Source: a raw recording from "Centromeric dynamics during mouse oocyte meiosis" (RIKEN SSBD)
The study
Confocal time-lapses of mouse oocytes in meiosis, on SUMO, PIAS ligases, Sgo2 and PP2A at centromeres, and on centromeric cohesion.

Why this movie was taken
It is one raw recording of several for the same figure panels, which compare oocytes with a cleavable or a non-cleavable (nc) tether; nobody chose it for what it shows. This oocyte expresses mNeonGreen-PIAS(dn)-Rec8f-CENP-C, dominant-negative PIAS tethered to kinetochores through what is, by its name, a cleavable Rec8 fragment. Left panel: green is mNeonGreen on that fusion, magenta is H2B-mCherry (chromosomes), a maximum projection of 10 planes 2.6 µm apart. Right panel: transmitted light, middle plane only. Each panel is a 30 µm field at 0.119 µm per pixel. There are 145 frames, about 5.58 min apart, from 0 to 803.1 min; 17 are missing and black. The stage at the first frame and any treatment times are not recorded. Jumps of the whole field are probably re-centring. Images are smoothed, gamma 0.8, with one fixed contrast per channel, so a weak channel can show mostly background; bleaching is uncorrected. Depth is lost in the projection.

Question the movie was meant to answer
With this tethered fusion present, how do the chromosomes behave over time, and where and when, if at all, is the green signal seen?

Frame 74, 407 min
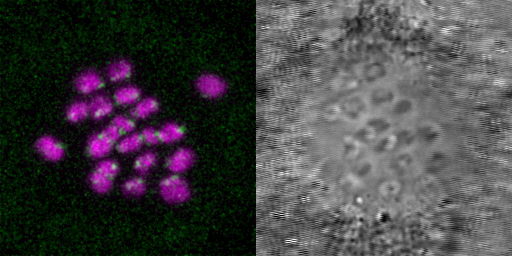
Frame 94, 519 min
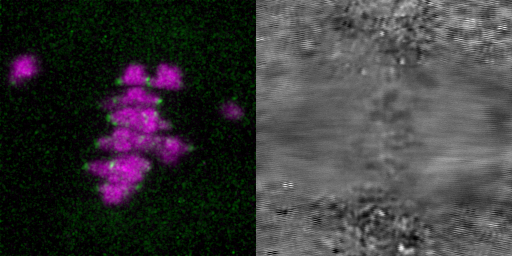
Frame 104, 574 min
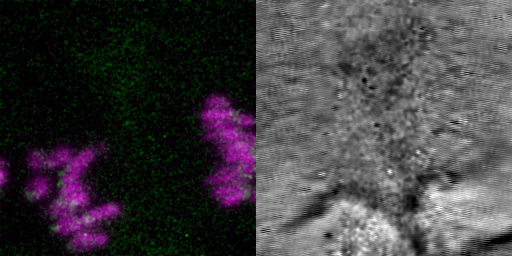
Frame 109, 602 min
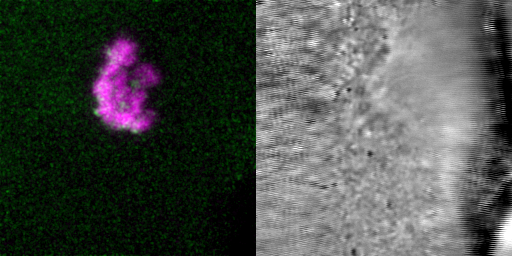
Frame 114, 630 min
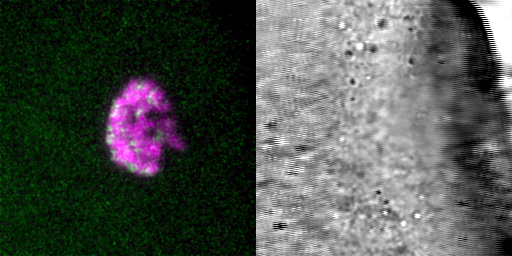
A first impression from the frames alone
Anaphase I probably begins with a full-sized body still off the plate near one pole. Frames: a large body lies about 10 µm or more from the plate at 480, 502, 519 and 547 min, and homologues part by 569. A body lies outside the left set at 574. Knowledge: meiosis I checkpoint control in mouse oocytes is known to tolerate some misaligned bivalents. Inference: a whole bivalent may have gone to one side, giving an aneuploid egg or polar body. It also briefly leaves the narrow field, so identity across the gap is not certain.

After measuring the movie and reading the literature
Chromosome pair off-centre shortly before egg division
In one of six filmed mouse eggs, a full-sized chromosome pair sat about 16 µm off the middle for some 80 minutes and was last seen there about 11 minutes before the others were seen parting, which fits a lapse of control already known in mouse eggs.

Whether this chromosome was still off the plate when anaphase began was not seen: the body was outside the field in the two frames that matter, and the z-stacks that would settle it are not available.

In meiosis I, the 20 chromosome pairs (bivalents) of a mouse oocyte normally gather at the spindle middle before homologues part. In one of six oocytes opened, one large pair did not for at least 80 minutes. It was seen in 11 of 11 decoded frames from 86 to 101, first 12.6 µm from the plate centre and then 15-17 µm, with no inward movement. Nine of these positions are clipped by the border; the two whole ones give 15.5 and 16.2 µm. Its H2B, 226 and 229 units, is above the median of the bodies measured earlier (181-201), so it is a whole bivalent. A green kinetochore focus lies on its outer side; attachment was not tested.

The plate was intact at frame 102 and split at 103. The body was last seen at 101, about 11 minutes before. The plate then drifted left, so an unmoved body would be out of view. At 104 a clipped body lies beyond the left set, where it would be expected. Against this, the plate's H2B sum rose from 2912 to 3207 at 102, about one large bivalent, so late joining is possible. I put anaphase with the pair still off the plate at about 75%, and its passage whole to one side at about 55%. Aneuploidy is untested: the sets overlap or touch the border, and the later plate cannot be counted.

The projection cannot create a lateral distance from the plate, but it does blur the H2B sums and the chromosome count. That limits two further details: a small body on the opposite side in frames 81-96, not detected from 97, and a hand count of 21 bodies in frames 77-78. An unpaired chromosome is possible, not shown.

Five siblings gave no repeat. In L56 an off-plate body moved from 7.9 to 2.9 µm from the plate edge before anaphase; the other four had nothing detached. With 1 of 4 cleavable and 0 of 2 non-cleavable oocytes, and none without the fusion, no cause can be assigned.

Papers opened state that mouse oocytes complete meiosis I despite rare or several misaligned bivalents (PMC3898714; PMC5665484). The source paper was not found. What remains is one more instance of a known event.

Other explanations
1. The body joined the plate between 101 and 103 while unseen: about 25%. For: the plate's H2B sum is highest at 102, by about one large bivalent, and it is out of view exactly then. Against: about 16 µm in 5.6-11 min after 80 min without approach; projected sums depend on overlap. Deciding test: wider z-stacks, not available.
2. The clipped body at 104 is a segregated homologue running ahead: about 45%. For: dim outlying homologues flank the sets at 103; only its edge is seen. Against: its height matches the earlier body, and it lies apart from the left set.
3. Origin. It is the outlier on the right of frames 51-78 that left the imaged depth and re-entered on the left (about 60%), or a chromosome that moved out of the array between 83 and 86 (about 40%; a body at (52,47) in frame 84). Checks. Frame 85 is missing.
4. Polar body, debris or neighbouring cell: under 3%; it has a kinetochore focus and bivalent-sized H2B and keeps its place relative to the plate.
5. Projection: a body off the plate in x and y is truly off it, because projection cannot create lateral distance, only hide more along z. Projection and the narrow field do affect the H2B sums, the count of 21, the small body's apparent size and the loss of the body at 102.
6. The small right body is the smallest bivalent (about 50%), a univalent (about 30%) or a bivalent partly outside the stack (about 20%).
7. The fusion causes it: not testable; 0 of 5 siblings repeat it.

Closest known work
Nearest opened: PMC5665484 (opened, passages) states that several misaligned bivalents have no impact on the timing of meiosis I, citing Lane et al. 2012; its reference list includes Sebestova et al. 2012, 'Lack of response to unaligned chromosomes in mammalian female gametes' (PMC3442912, not opened, title only). PMC3898714 (opened, passages) states that the first meiotic division is unaffected by rare achiasmatic chromosomes or misaligned bivalents. Same: mouse oocytes dividing with misaligned bivalents. Different: no tethered PIAS fusion. Both cite earlier work for this, which I did not open. PMC3220673 (opened, passages) is a partial counterpoint: a single bivalent keeps the checkpoint active in half-oocytes. PMC5222697 (abstract only): GEI-17/PIAS acts in congression in worm oocytes; no link shown here. PMC2082075 opened, no match for the words searched. Left as new: nothing general, only one more instance, in an oocyte with this fusion.

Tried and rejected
Aneuploidy from H2B sums: rejected, since projection overlap and the border exceed one bivalent in error. Counting second-meiosis chromosomes: not resolved. Reading the small off-plate bodies at 122-140 as products of this bivalent: not traceable. Calling the small right body a truncated bivalent: less likely from its narrow width (sd 4.0-4.6 px), but not excluded. Following the body after 104: it leaves the field. Measurements against my reading: the plate's H2B rise at 102; nine of 11 positions clipped by the border; the small body no longer detected from 97, so it may have aligned or left the imaged depth; no separate body beside the set from 109; 0 of 5 repeats.

